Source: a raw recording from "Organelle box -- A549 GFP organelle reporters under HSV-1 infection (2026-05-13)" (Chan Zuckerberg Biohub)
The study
Live A549 human lung adenocarcinoma cells, each well carrying one GFP-tagged organelle marker, are filmed uninfected or with mCherry-tagged herpes simplex virus 1 (HSV-1) at MOI 3, on a spinning-disk confocal. The collection covers eight markers, so that organelles can be compared with and without virus.

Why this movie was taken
It is one of 15 infected fields of well B4 with the VPS35 marker; 9 uninfected fields come from well A4. It was not chosen for what it shows and may be uneventful. Four panels of one field: top left, GFP-VPS35 (retromer / endosomes), maximum projection that may not span the whole cell depth; top right, label-free phase, one plane; bottom left, viral mCherry, which fills infected cells, one plane; bottom right, Hoechst (DNA), one plane. Eight frames, at 0, 3, 6, 9, 12, 15, 18 and 21 h after virus was added; 0.352 µm per pixel. Cells can move, divide or detach unseen between frames. Fluorescence has gamma 0.7 and fixed contrast, and the brightest parts can saturate. There is no correction for bleaching, drift or focus. Fields of one well may overlap and are not independent replicates.

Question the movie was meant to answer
Do the VPS35 signal, cell shape, nuclei and viral mCherry change over 21 h after virus is added, and if so when and in which cells?

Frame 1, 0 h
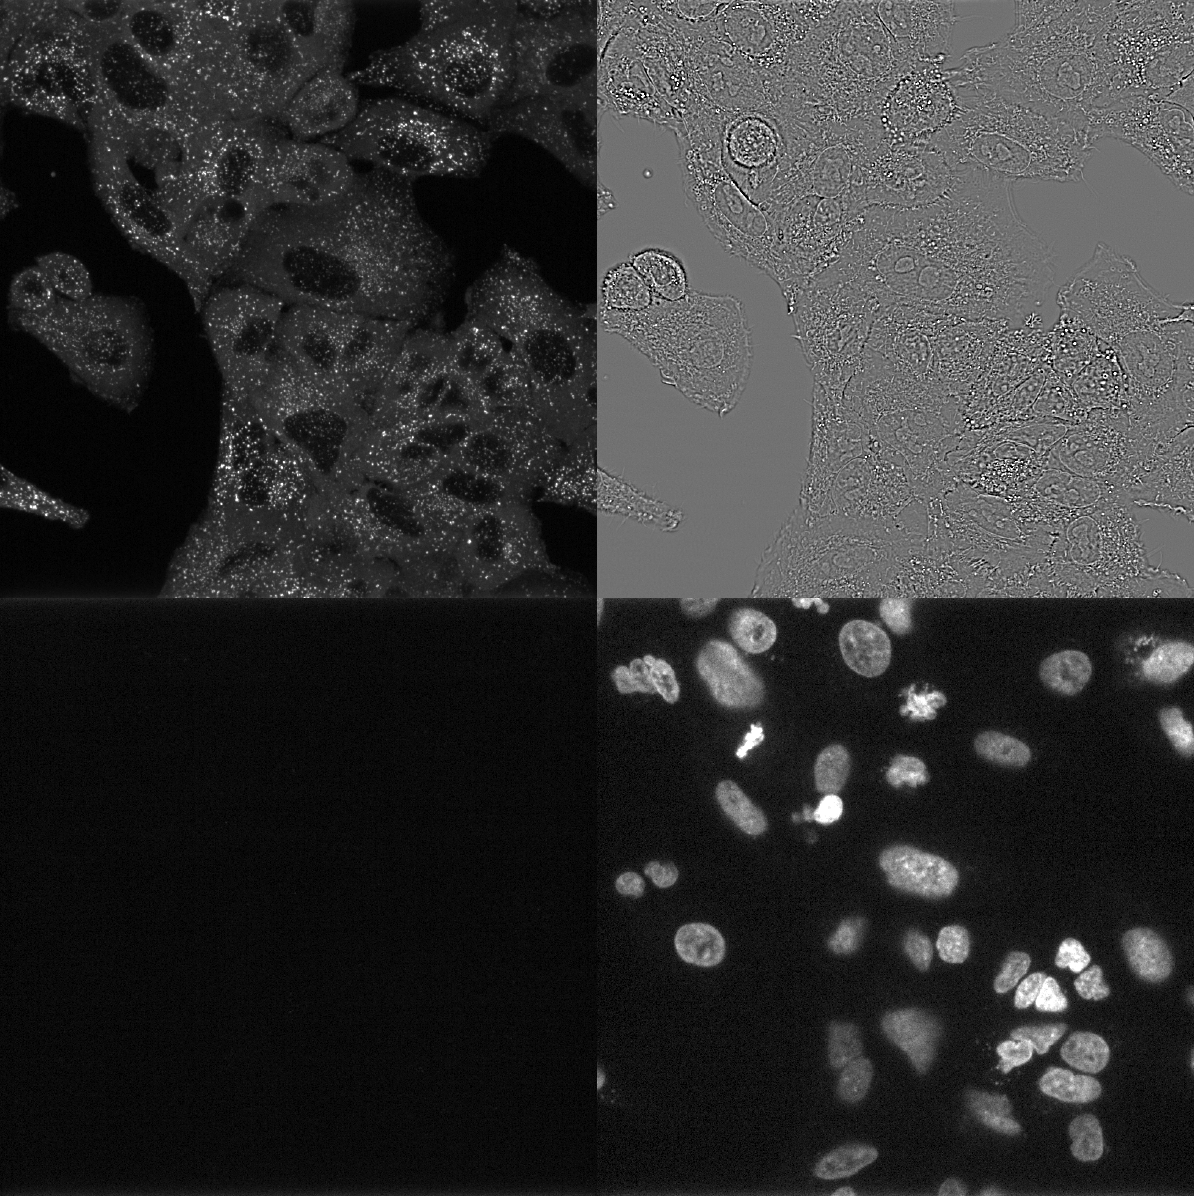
These A549 cells are a spreading epithelial-type cancer line, growing here as a flat, joined sheet with open gaps at its edges. VPS35 is a core subunit of retromer, the complex that gathers cargo on endosomes and sends it back to the Golgi or plasma membrane instead of to lysosomes. It cycles between cytosol and endosomal membrane, which fits the many GFP-VPS35 puncta over a dim diffuse pool, largely excluded from nuclei. Most cells scatter their endosomes widely, while a few concentrate brighter puncta around the nucleus.

HSV-1 delivers its genome to the nucleus, where viral genes are transcribed and DNA is replicated and packaged; capsids then acquire their envelopes on cytoplasmic membranes that, in other work, include recycling endocytic membranes (PMC8262985). The experiment asks whether infection reorganises retromer endosomes.

At 0 h no cell shows viral mCherry above background, as expected before viral gene expression, so this frame is the baseline. The population is still proliferating: a rounded cell near the sheet's edge holds a compact, plate-like chromosome mass, and others with clumped chromatin are probably entering mitosis. A small rounded pair may be recent daughters. One very dense, smooth DNA body has small DNA satellites beside it, but it lies inside a nuclear outline in a spread cell full of VPS35 puncta, so a faulty mitosis is at least as likely as early death. Irregular nuclei therefore precede any detectable infection.

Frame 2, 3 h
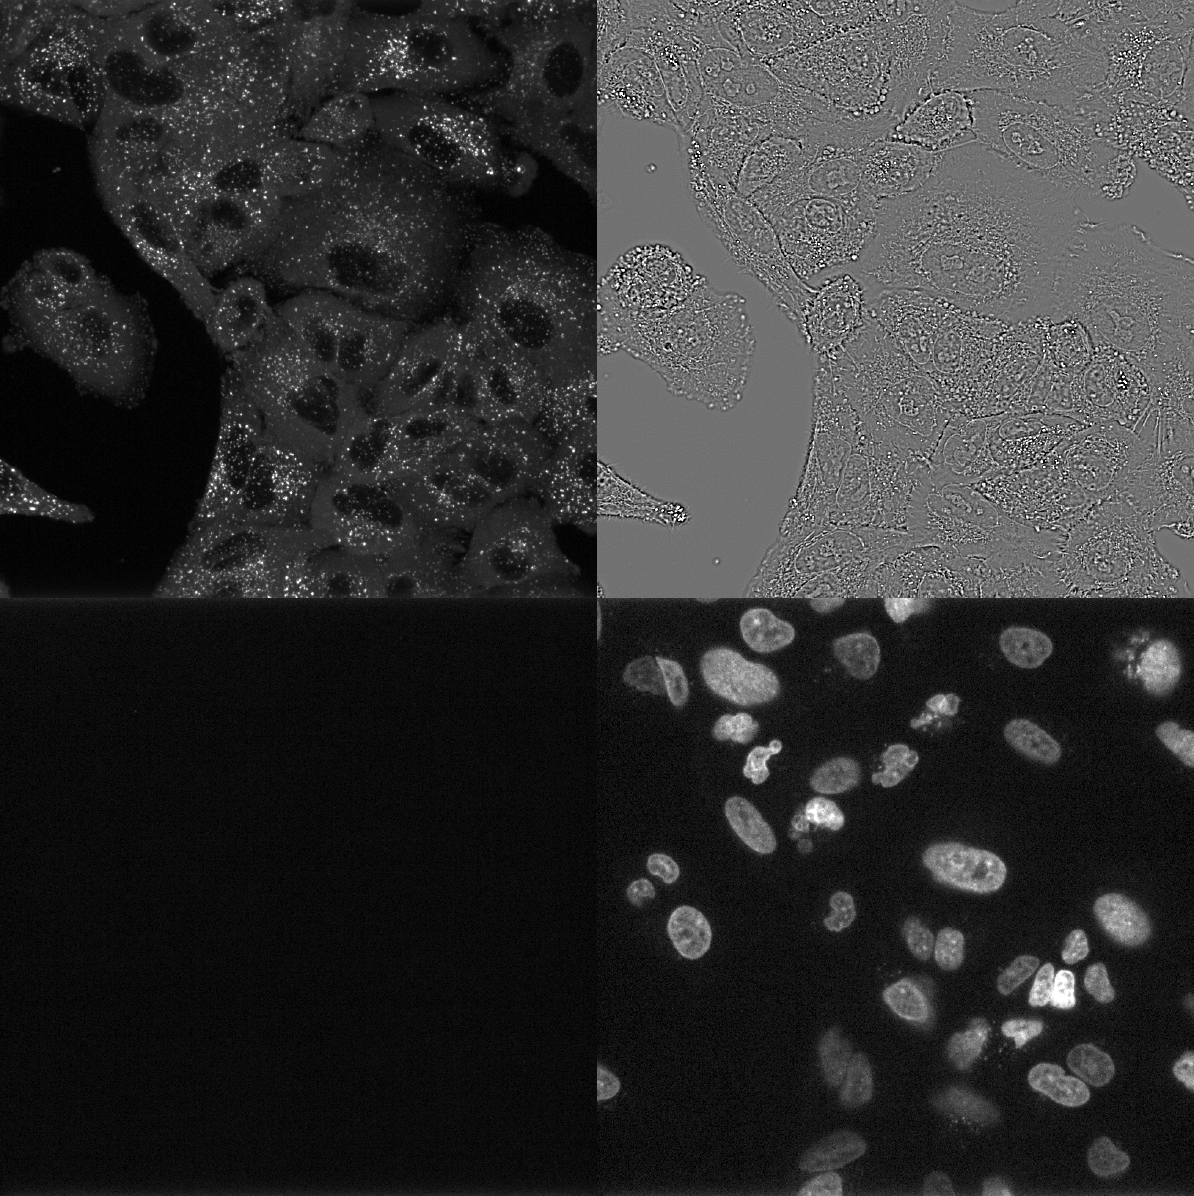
At 3 h the system is still in the pre-detectable phase: no cell shows viral mCherry above background. Viral entry and early transcription could be under way unseen, since fluorescent protein must accumulate and mature first. GFP-VPS35 remains in discrete puncta outside the nuclei, scattered in most cells and clustered beside the nucleus in a few, so retromer endosomes show no common redistribution.

What changed is mostly cell-cycle and motility behaviour. Near the sheet's edge, the rounded mitotic cell and its chromosome plate are gone, replaced by two small, lobed nuclei in flatter cells, probably its daughters. The two clumped-chromatin cells now have less condensed, lobed nuclei, one with small DNA fragments beside it. No clear daughter pairs are visible, so faulty division or mitotic slippage is possible, but a three-hour gap cannot settle it.

The dense DNA body has loosened into a textured nucleus with satellite bodies, and its cell is still spread, which favours abnormal mitotic exit over early death.

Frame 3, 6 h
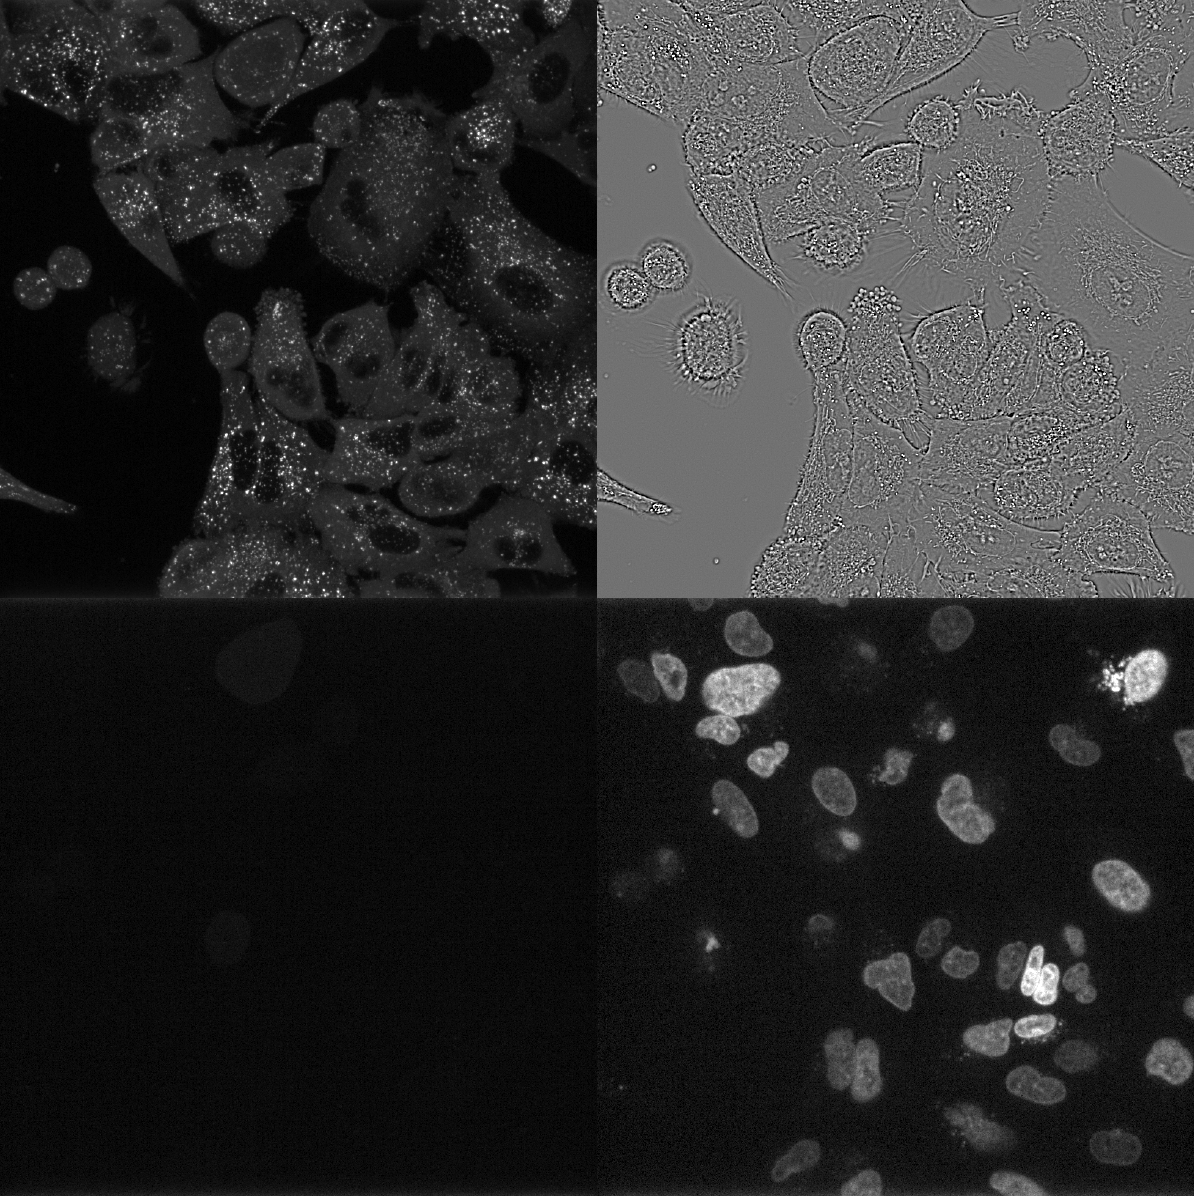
Infected cells are now making detectable viral protein, and the sheet is losing its cohesion. Very faint mCherry fills an oval, contracted cell in the upper sheet and a rounded cell at the sheet's edge; fainter still, but above background, are two touching cells between them and the isolated spherical pair. At MOI 3 most cells should have been infected, so the reporter probably lags behind infection.

Contraction is much wider than mCherry: gaps split the sheet, the area covered by cells falls from about 81% to 71%, and the isolated island is now a pair of small spheres and a rounded cell with retraction fibres. Uninfected fields keep closing their gaps over the same hours, so this fits early HSV-1 cytopathic effect, in which cells lose adhesion and reorganise their actin, better than general stress. Mitotic rounding could add to it. That fibre-bearing cell holds a small DNA clump, mitotic or dying. Other rounded cells' nuclei look dim, partly because they have lifted out of the plane.

GFP-VPS35 puncta are about a third sparser in the oval mCherry-positive cell than in that area of the sheet at 3 h, hinting that some retromer is leaving endosomes. Most flat cells keep their puncta, and a thicker rounded cell would also show more haze.

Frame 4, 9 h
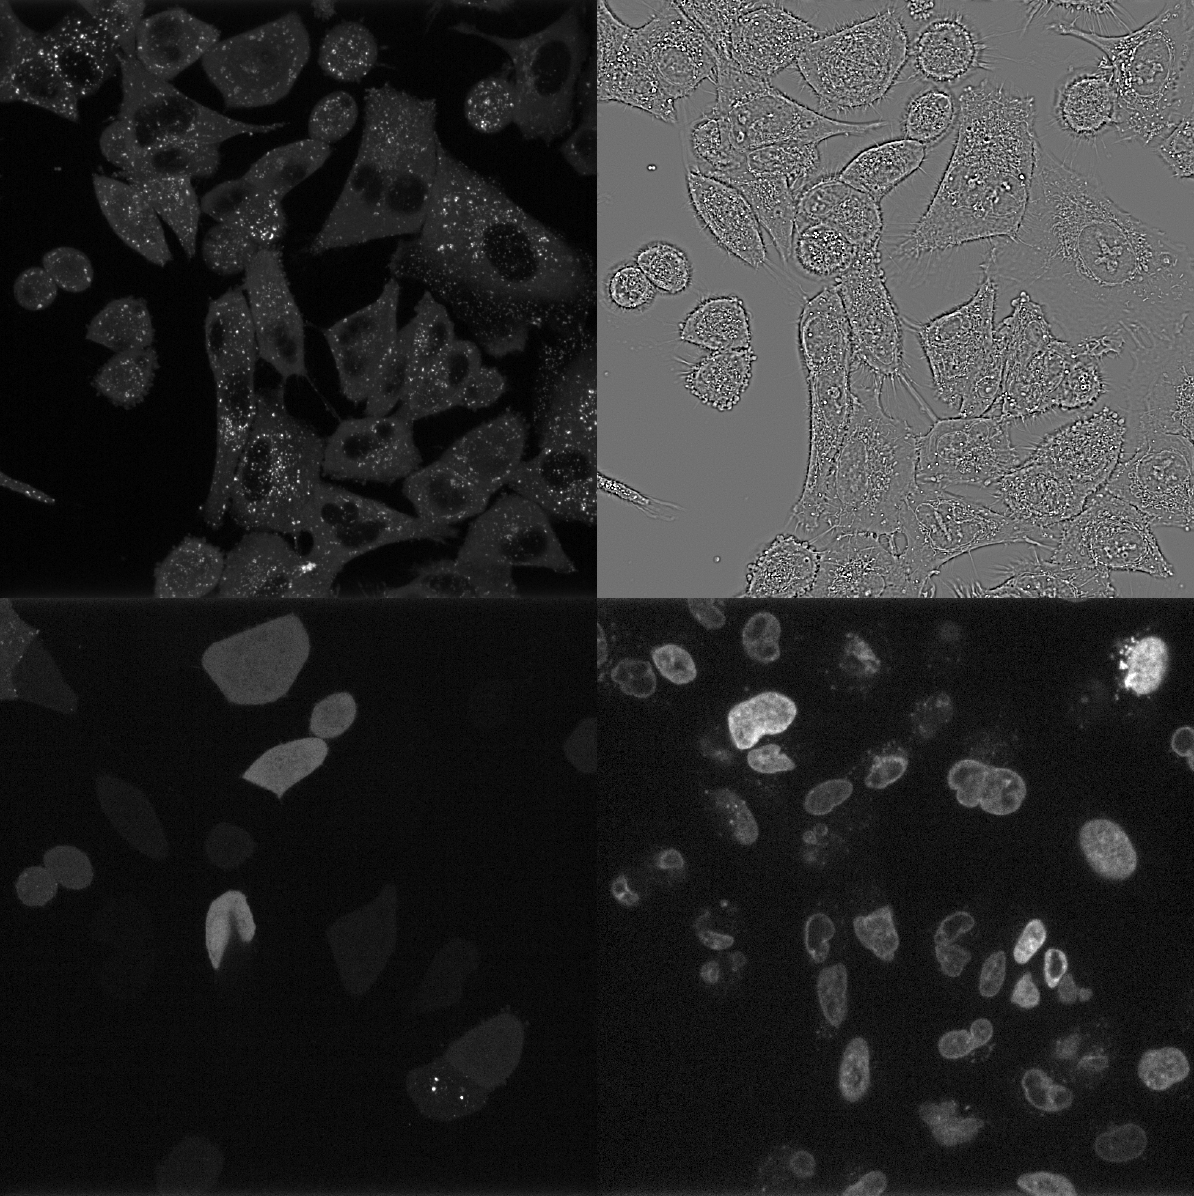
Viral gene expression is now plain but uneven, and the virus appears to be remodelling host nuclei. mCherry is bright in four cells of the upper and central sheet, all of them cells with a trace at 6 h, so the early starters keep their lead. It is dimmer in many others, probably reflecting staggered onset. One dim cell in the lower sheet already has a few bright mCherry foci inside its hollowing nucleus, so some tagged product is collecting there rather than filling the cell evenly. Many nuclei have become Hoechst-poor inside with a thin chromatin rim. In other work, HSV-1 replication compartments push host chromatin outward like this (PMC6832731). Some hollowing nuclei have faint mCherry, and the large bilobed nucleus has none clearly detectable, so nuclear change can apparently precede the reporter. Enlarged nucleoli could contribute.

Cells pull further apart, some elongating and trailing retraction fibres, as adhesion fails. The isolated fibre-bearing cell is now two, so its DNA clump was probably mitotic.

VPS35 puncta thin out in several contracted cells. The oval cell keeps the sparse puncta it had at 6 h, so four-fold or greater viral protein accumulation brings no further loss of retromer from its endosomes. The largest flat, mCherry-negative cell keeps its puncta and filled nucleus.

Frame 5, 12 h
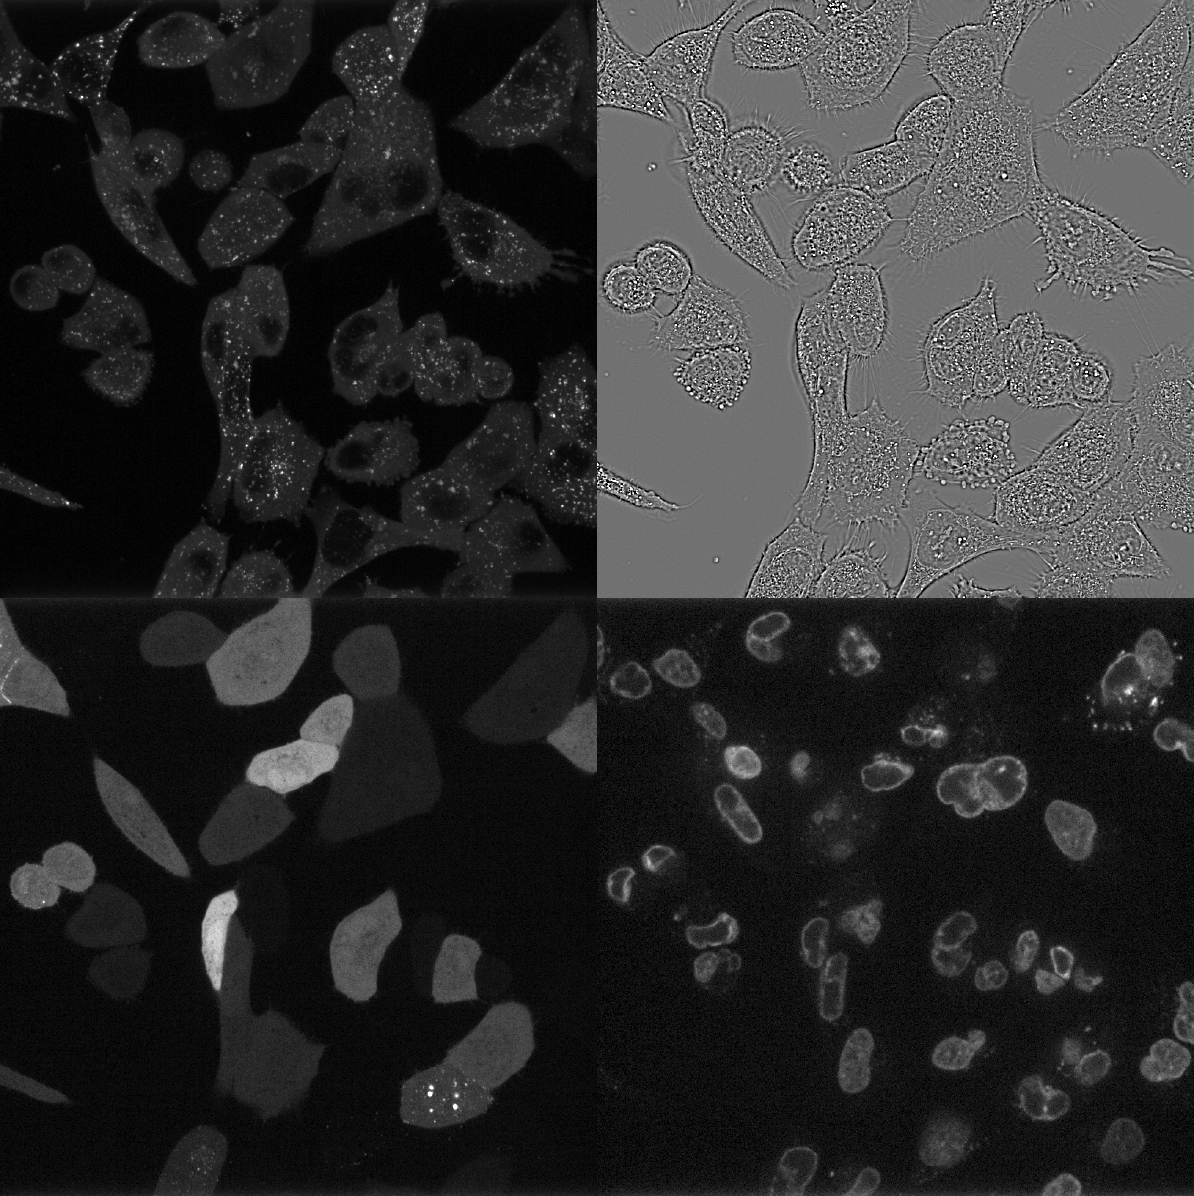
Viral gene expression has spread to most of the field, from about a quarter to nearly three quarters of the cell area: the four brightest cells of 9 h remain strongly mCherry-positive, while cells that were faint or negative now fill in at very different levels. This fits staggered onset rather than one synchronous wave. Cells may also be fusing. In the central sheet, a dim rounded cell and the larger mCherry-negative cell it overlapped are now one oval outline evenly filled with mCherry, as expected if their cytoplasms had joined. The large bilobed nucleus is now hollow with a sharp chromatin rim, in a faintly mCherry-positive cell, which supports nuclear remodelling preceding visible reporter. Several nuclei, including those of the isolated spherical pair, have chromatin bars crossing Hoechst-poor interiors, probably trapped between expanding replication compartments. The lower-sheet cell gains more mCherry foci, the brightest still within its hollow nucleus, possibly viral protein assemblies or aggregates.

The largest flat cell has contracted onto blunt processes, still mCherry-negative with a mostly filled nucleus, so shape loss can also precede reporter, or be independent of infection. Another mCherry-negative cell is blebbing.

GFP-VPS35 puncta look sparser in several strongly positive cells, but persist in others. In the oval and the focus-bearing cells they are also coarser, so endosomes may be clustering or swelling as well as losing retromer.

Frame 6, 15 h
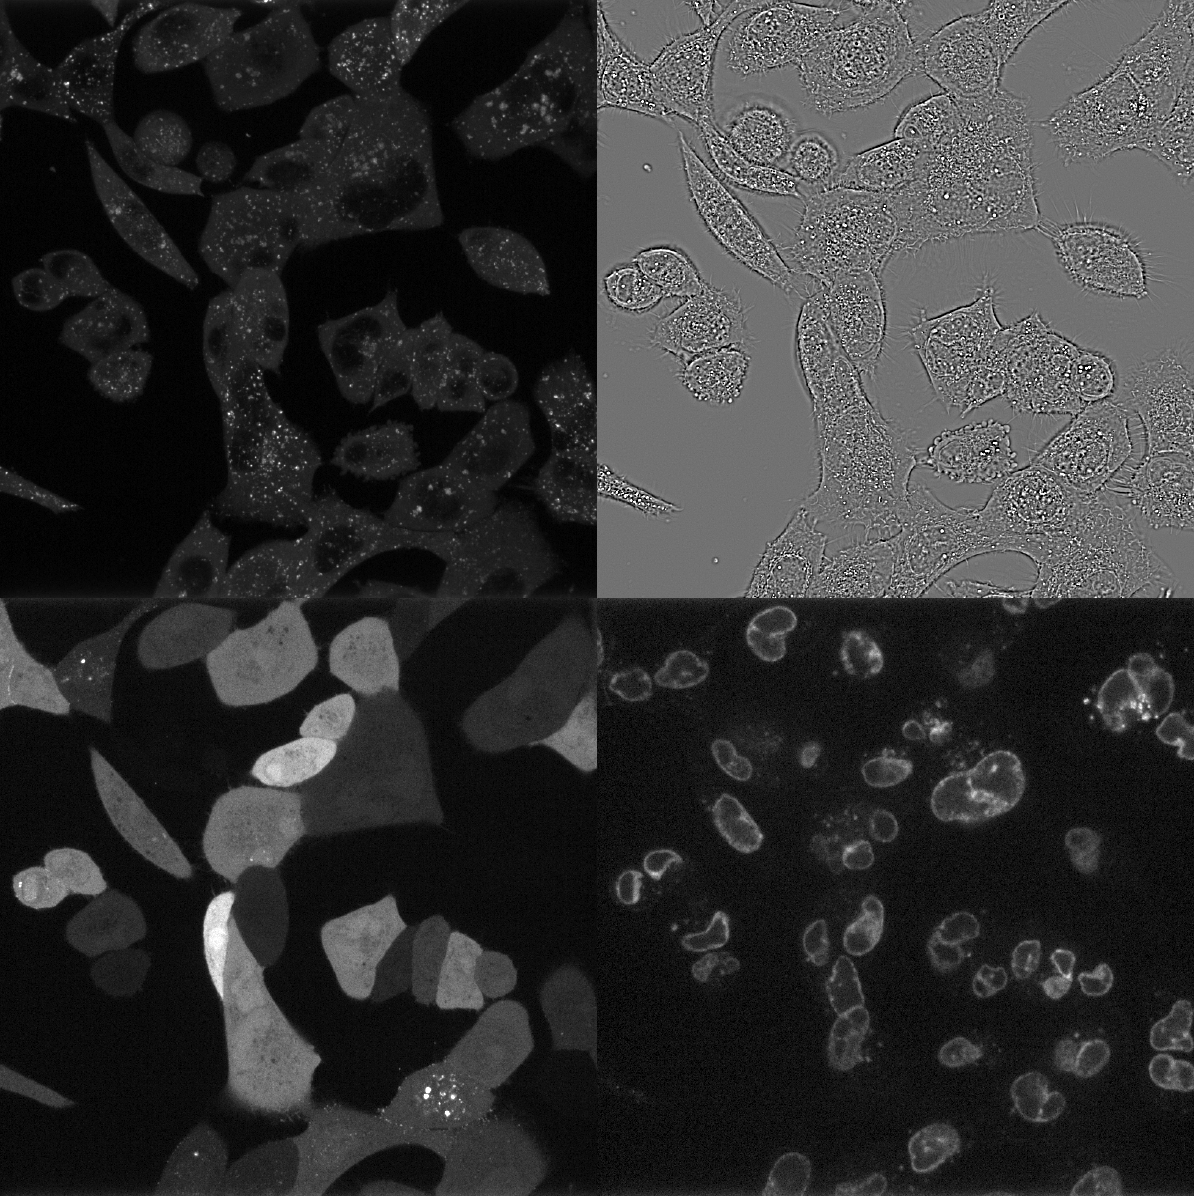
Viral gene expression is still recruiting cells and accelerating in those it reached late; reporter now fills about nine tenths of the cell area. Several mCherry-negative cells in the lower and upper sheet now show it, while the broad lower cell rises from dim to bright. That cell now holds two adjacent nuclei in one evenly filled cytoplasm. The nuclei lay well apart in separate-looking cells earlier, so fusion is more likely than an old binucleate cell. The central cell likewise shows at least two hollow nuclei. mCherry foci have multiplied in the lower-sheet cell and appeared in a few others. Most mCherry-positive cells now have chromatin-rimmed, hollow nuclei, and the large bilobed nucleus has a chromatin bar between its lobes.

Some infected cells are also spreading again: the central cell grows from about 620 to 870 µm², and the central sheet and lower margin re-form contacts, so I overstated adhesion failure as progressive. The gain is local, because other cells still shrink and total cover stays near 55%. The former largest flat cell shrinks to a lens, the larger upper rounded cell stays round and the blebbing cell persists, all without clear mCherry; the small rounded cell beside them is just becoming positive.

GFP-VPS35 forms larger, clustered spots in the large bilobed-nucleus cell and one upper-right cell, suggesting swollen or gathered endosomes. Puncta elsewhere persist, so wholesale retromer loss looks unlikely.

